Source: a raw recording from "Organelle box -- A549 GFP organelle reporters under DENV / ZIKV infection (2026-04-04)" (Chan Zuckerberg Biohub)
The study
Live A549 human lung adenocarcinoma cells, each well carrying one GFP-tagged organelle marker, were imaged in 3D on a spinning-disk confocal. Each marker was filmed uninfected, with dengue virus and with Zika virus, normally one well per condition.

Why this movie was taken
It is one of nine fields from the dengue well (D2) of the EDC4 line; nobody chose it for what it shows. Left panel: GFP-tagged EDC4, a P-body marker, as a maximum projection that may not span the cells' whole depth (gamma 0.7, fixed contrast, brightest parts can saturate). Right panel: label-free phase of the same field, one plane. 0.352 µm per pixel. Five frames, at 0, 6, 12, 18 and 24 h after the first; filming began a few hours after virus was added, exact delay and dose not given. No channel reports which cells are infected. Cells can move, divide or detach unseen between frames. Bleaching, drift and focus are uncorrected. Fields of one well may overlap and are not independent replicates. Uninfected (D1) and Zika (D3) fields are available for comparison.

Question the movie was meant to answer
Over 24 h in a dengue-exposed well, what happens, if anything, to the EDC4-GFP signal and to the cells' number, shape and arrangement?

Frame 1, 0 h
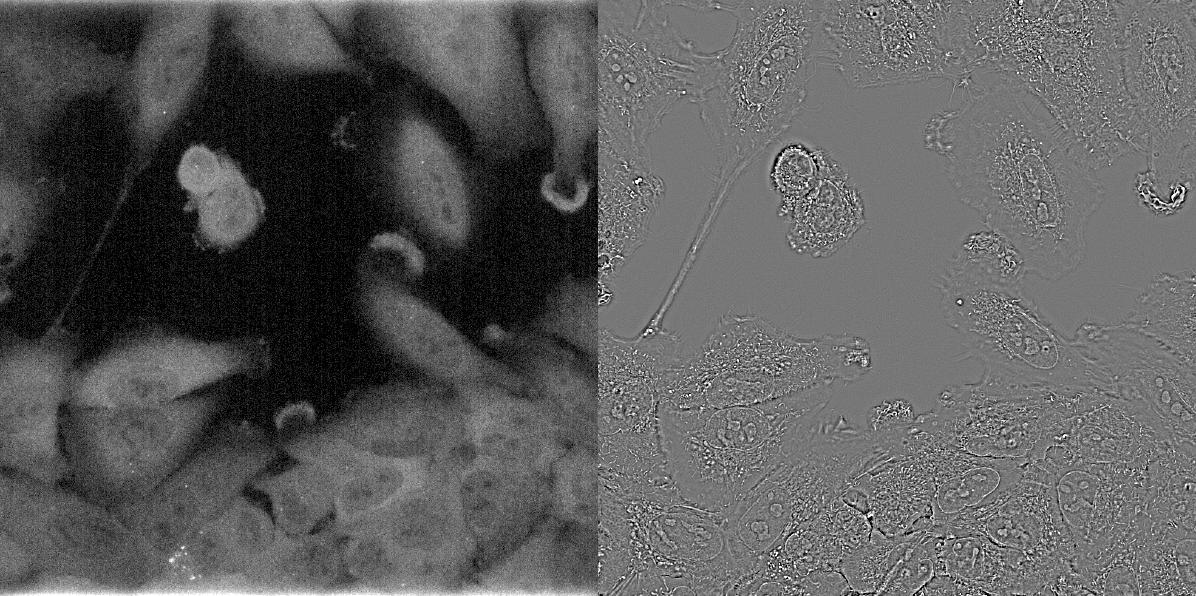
These A549 cells carry GFP-tagged EDC4, a scaffold that helps join the decapping enzyme DCP2 and its activator DCP1. In mRNA turnover, decapping exposes transcripts to the exonuclease XRN1. Part of this machinery condenses with untranslated mRNA into P-bodies, which exchange components with a soluble pool. Dengue's capped RNA genome is translated and copied at ER membranes in the same cytoplasm. In other studies, flaviviral RNA fragments stall XRN1 and infection can disrupt P-bodies (PMC3939463), so the movie asks whether EDC4 redistributes and whether cells survive and spread.

At this point, a few hours after exposure, most of the signal is diffuse, with darker nucleoli in many nuclei. Distinct puncta, the candidate P-bodies, are sparse apart from a cluster in one cell of the crowded lower layer. Those puncta overlie coarse granules beside the cell's nucleus, so they could instead be autofluorescent lysosomes or other vesicles. Much EDC4 is probably soluble, though weak tagging and projection blur could hide small bodies.

Most cells are flat and adherent, with clear nuclei and nucleoli in phase. They border a cell-free gap, where several extend ruffled edges that look like crescents of signal; one trails a long, thin process. Two compact cells in the gap look brighter, probably partly because they are thicker; recent division, poor attachment or stress could explain them. Nothing here identifies infected cells.

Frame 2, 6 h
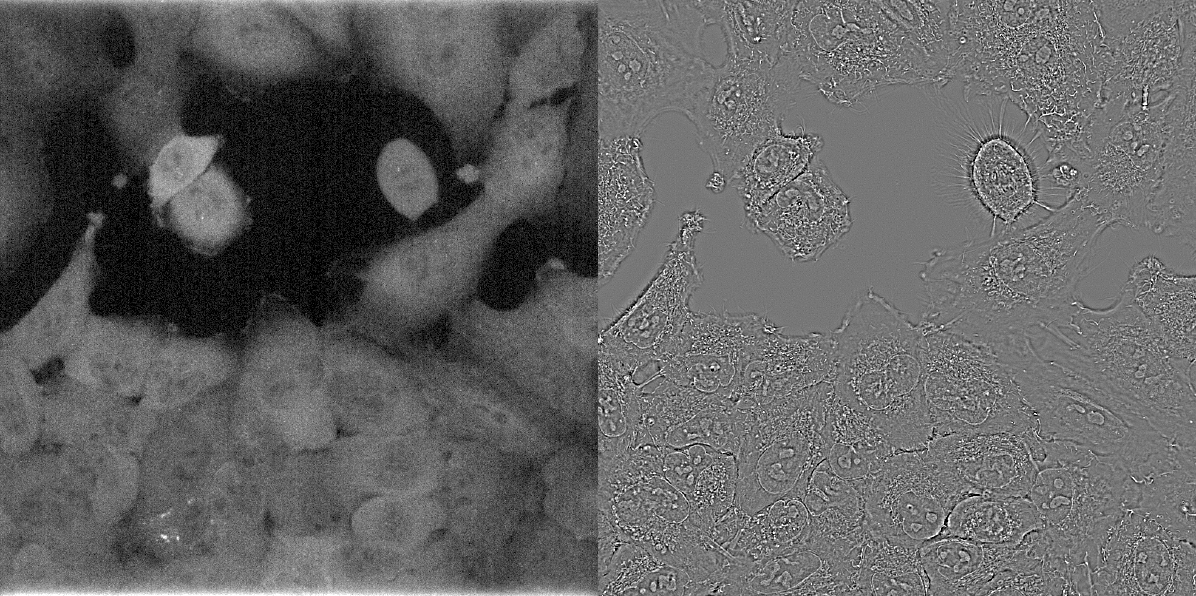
The cells are closing in on the open space, while EDC4 stays mostly diffuse. Lower-layer cells have pushed their border into the gap, and an elongated cell now bridges toward the right-hand group. The most prominent ruffles and the long process have gone, so those protrusions were probably transient products of migration.

The compact pair has flattened into two polygonal cells sharing a straight contact. That weakens poor attachment or stress as explanations and fits spreading after division, though no division was seen.

Nearby, a cell, probably the flat one seen there before, has contracted into an oval ringed by retraction fibres, thin tethers left as its margin withdrew. It could be preparing for mitosis or losing adhesion; virus-induced damage is possible but untested. Its brighter EDC4 signal probably reflects thickness more than new protein.

A punctate cluster persists in the lower layer with few distinct puncta elsewhere, so neither widespread P-body assembly nor loss is evident.

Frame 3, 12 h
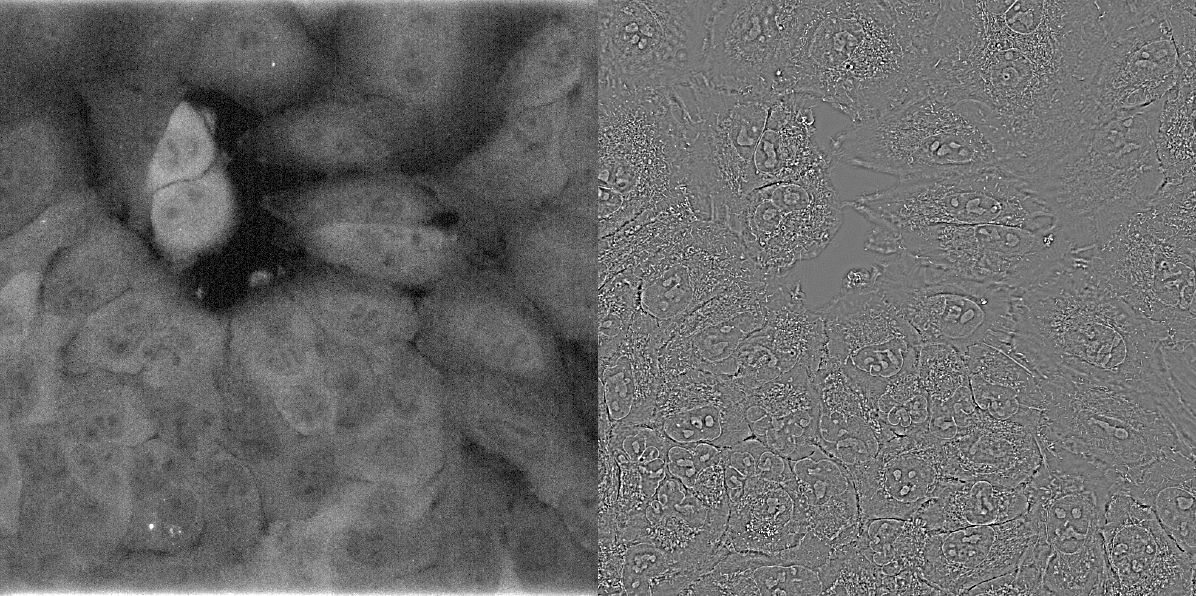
The cells have nearly closed the gap through migration, spreading and probably division, leaving only a narrow cleft. The lower layer has advanced and packs more small cells with intact nuclei and nucleoli, so the population appears to be growing. Several of these nuclei are now notched or lobed, some curving around a granular patch of cytoplasm. Crowding, or organelles gathering beside the nucleus, could be bending them; dengue replication membranes are another possibility, but nothing here marks them.

The contracted oval cell is gone. Near its former position, two elongated cells lie side by side along a long, straight contact. They could be its daughters, but the lower one is brighter and lies close to where the bridging cell was, so it may be that cell, with the oval one simply respread beside it. Detachment while neighbours arrived also remains possible, and six unseen hours cannot separate these outcomes.

The compact pair stays together and brighter than its neighbours, at about 1.6 times the typical cell signal. Shared higher EDC4-GFP expression, inherited from one mother, now seems as plausible as thickness.

EDC4 remains mainly diffuse. The lower-layer cluster persists with fewer distinct spots, still over the coarse granules beside the nucleus, and isolated puncta appear elsewhere, including one in the bright pair, as at 6 h. The candidate P-bodies show no field-wide shift, nor the cells obvious virus-induced damage; infection itself remains unreported.

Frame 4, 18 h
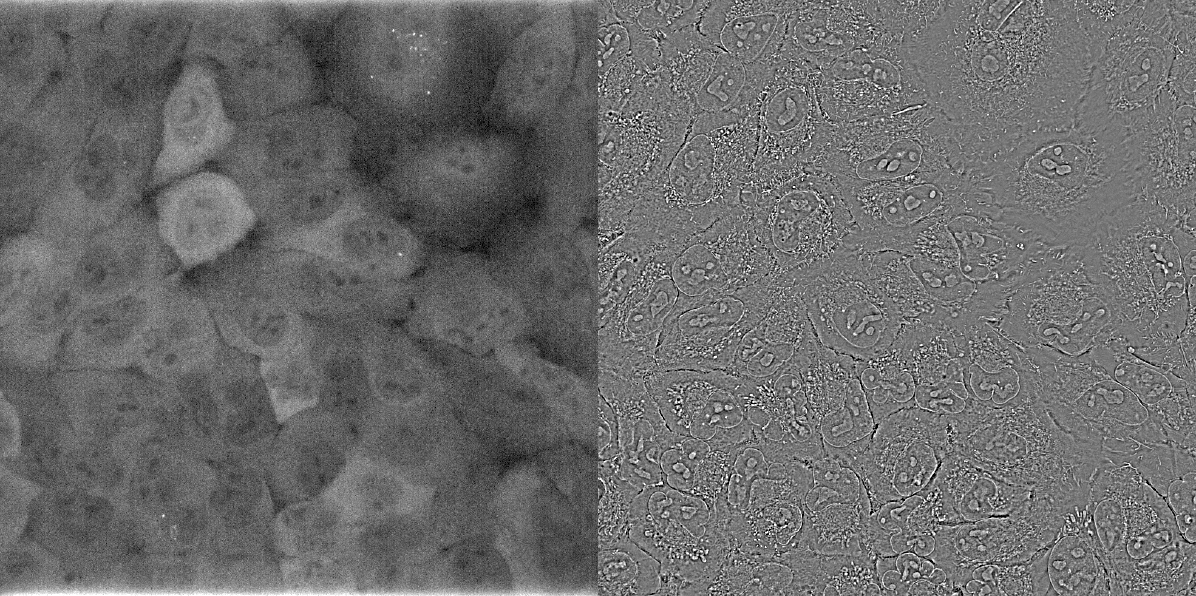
The cells have closed the gap, probably through continued migration, spreading and some division, and now form a nearly continuous layer with well-defined nuclei and nucleoli. No widespread rounding or detachment is visible, so any infection present has not visibly stopped the population covering the surface.

In the crowded lower layer, more nuclei have become notched, bent or deeply lobed, often around a rounded, granular patch of cytoplasm. In other work dengue replication membranes gather in compartments beside the nucleus (PMC10754076), and such a mass might indent it. Ordinary Golgi and lysosomes crowd the same place, however, and tight packing can also fold nuclei, so this is not a sign of infection by itself.

The bright pair has been drawn into this layer. Its shared contact has loosened and its corners are pulled out, probably by adhesion and traction between neighbours. Both cells remain brighter than the cells around them, which favours higher EDC4-GFP expression over thickness alone.

One large, flat cell near the upper edge now holds a cluster of puncta, mostly to one side of its nucleus, where few were distinct before. EDC4 may have condensed into P-bodies there, through stress or a rise in untranslated mRNA, but autofluorescent lysosomes or a shift in cell position or focus could look similar. Meanwhile the lower-layer cluster has become fainter, and most cells stay diffuse. These opposite, single-cell changes do not amount to a dengue-wide response.

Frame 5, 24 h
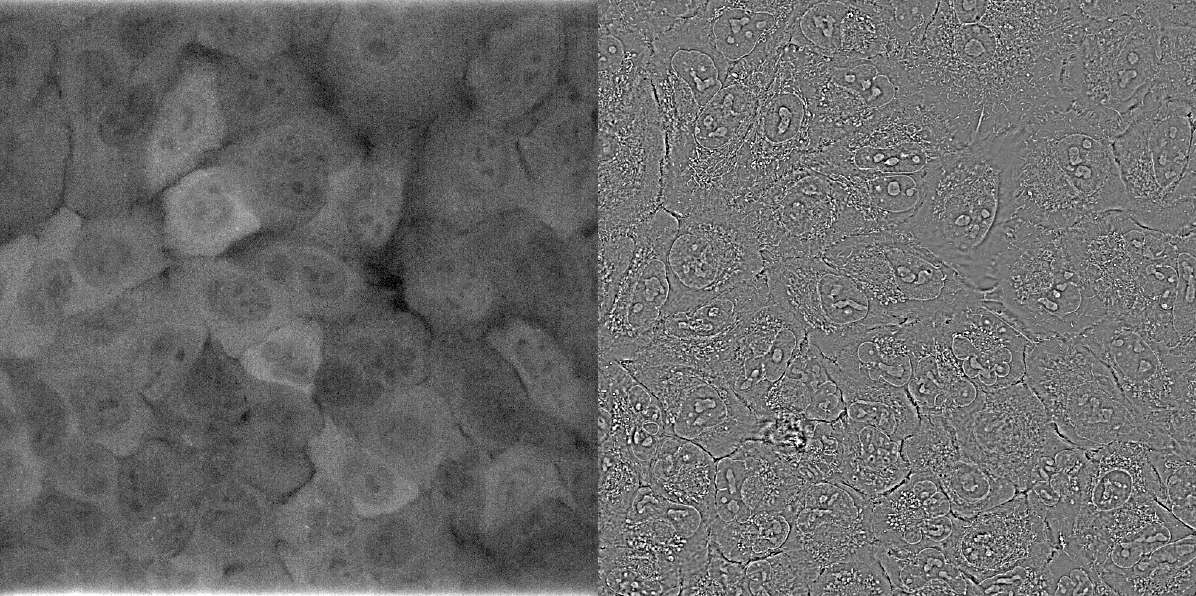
The cells are now packing the layer more tightly rather than crossing open ground. Neighbours press into polygons with sharper borders, as expected when growth and movement continue in little space. Right of centre, a small dark opening or very thin lamella has appeared between cells since 18 h, away from the last cleft at 12 h. Cells there have probably pulled back or rearranged, so the layer is still mobile.

The large flat cell near the upper edge is still there with its nucleus, but its punctate cluster is no longer visible. If those spots were P-bodies, they have probably dissolved; dispersal, organelle turnover or a focus change could also hide them. Only faint lower-layer specks remain. EDC4 stays mostly diffuse, and this one-cell change does not establish dengue-driven P-body loss.

The bright pair remains adjacent but stands out less than at 12 h, now about 1.4 times the typical cell signal. Spreading or dilution may explain this better than bleaching, since the typical signal across the field has hardly changed.

Deeply lobed or crescent nuclei around granular cytoplasm remain common in the lower layer. Uninfected fields of similar crowding contain them too, apparently less often, so crowding may account for part of the shape and a viral contribution is unproven. A dark, granular clump, new in the lower layer, may be a dying cell or settled debris. Most other nuclei keep a clear outline, so no widespread cell death is evident by 24 h.

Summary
In A549 cells, EDC4 helps couple mRNA decapping factors, shuttling between a soluble pool and P-bodies. Here EDC4-GFP stayed mainly diffuse from 0 to 24 h, with darker nucleoli, so most of it was probably soluble. One lower-layer cluster of puncta was clear at 0–12 h, then faded to specks; it overlay coarse granules beside a nucleus, so it may be lysosomes rather than P-bodies. Another cluster lay beside the nucleus of a large flat cell at 18 h and was gone at 24 h.

Meanwhile the cells filled their open space. Ruffled cells bordered a wide gap at 0 h; they advanced by 6 h, left a cleft at 12 h and closed it by 18 h. By 24 h they had packed into polygons, with one small new opening or thin lamella. A compact pair flattened by 6 h. One cell rounded on retraction fibres at 6 h and was gone at 12 h; division, respreading and loss all remain possible. Many lower-layer nuclei became lobed from 12 h. Migration, spreading and probably proliferation drove closure.

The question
The movie answers the descriptive question, but not whether dengue caused anything. EDC4-GFP showed no lasting field-wide redistribution or dimming in these five frames; punctate changes were confined to a few cells. Nuclei in view roughly doubled, from about 30 to about 60 by eye, through division, immigration or both. Cells became smaller in the lower layer and nearly confluent, without widespread rounding or loss. Uninfected fields behave similarly: low-signal area fell from about 60% to 1–2% in two of them, against 46% to under 1% here. One uninfected cell carried many bright puncta from 0 to 24 h, so a punctate cell is not a sign of dengue. Another field of the same dengue well did show several granular, blebbed clumps by 24 h, so this field does not speak for the whole well. Infection is unreported, small P-bodies may be missed, and each condition is one well. Z-resolved puncta counts, viral staining and replicate wells are needed.

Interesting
1. The large flat cell gained and lost its perinuclear puncta within 12 h. This could be reversible P-body assembly during a translational lull, or autofluorescent lysosomes. Unlike the lower-layer cluster, these puncta did not clearly follow phase granules. The change is clear; its identity is uncertain. Image every few minutes, then stain DCP1A, LAMP1 and viral RNA, checking untagged cells.

2. The bright pair stayed brighter than its neighbours through flattening, at about 1.6 times the typical cell at 6–12 h and 1.4 times at 24 h, and other sharply bounded bright cells stood out at 18–24 h. EDC4-GFP level may be inherited through divisions, perhaps with effects on P-body assembly. I am moderately confident that expression differs, less so of kinship. Track lineages with a volume marker and measure EDC4 per cell.

3. Many lower-layer nuclei became notched, crescent or deeply lobed around a granular patch of cytoplasm between 12 and 24 h. By unblinded eye, roughly three in ten nuclei looked this way at 24 h in this and another dengue field, against one or two in ten in three uninfected fields. Dengue gathers its replication membranes beside the nucleus in other cells (PMC10754076) and could be indenting it, but crowding is a strong rival: a dense Zika field already had such nuclei in its first frame. Confidence in a viral cause is low. Count blind at matched density, with a lamin stain, an ER marker and double-stranded RNA staining.

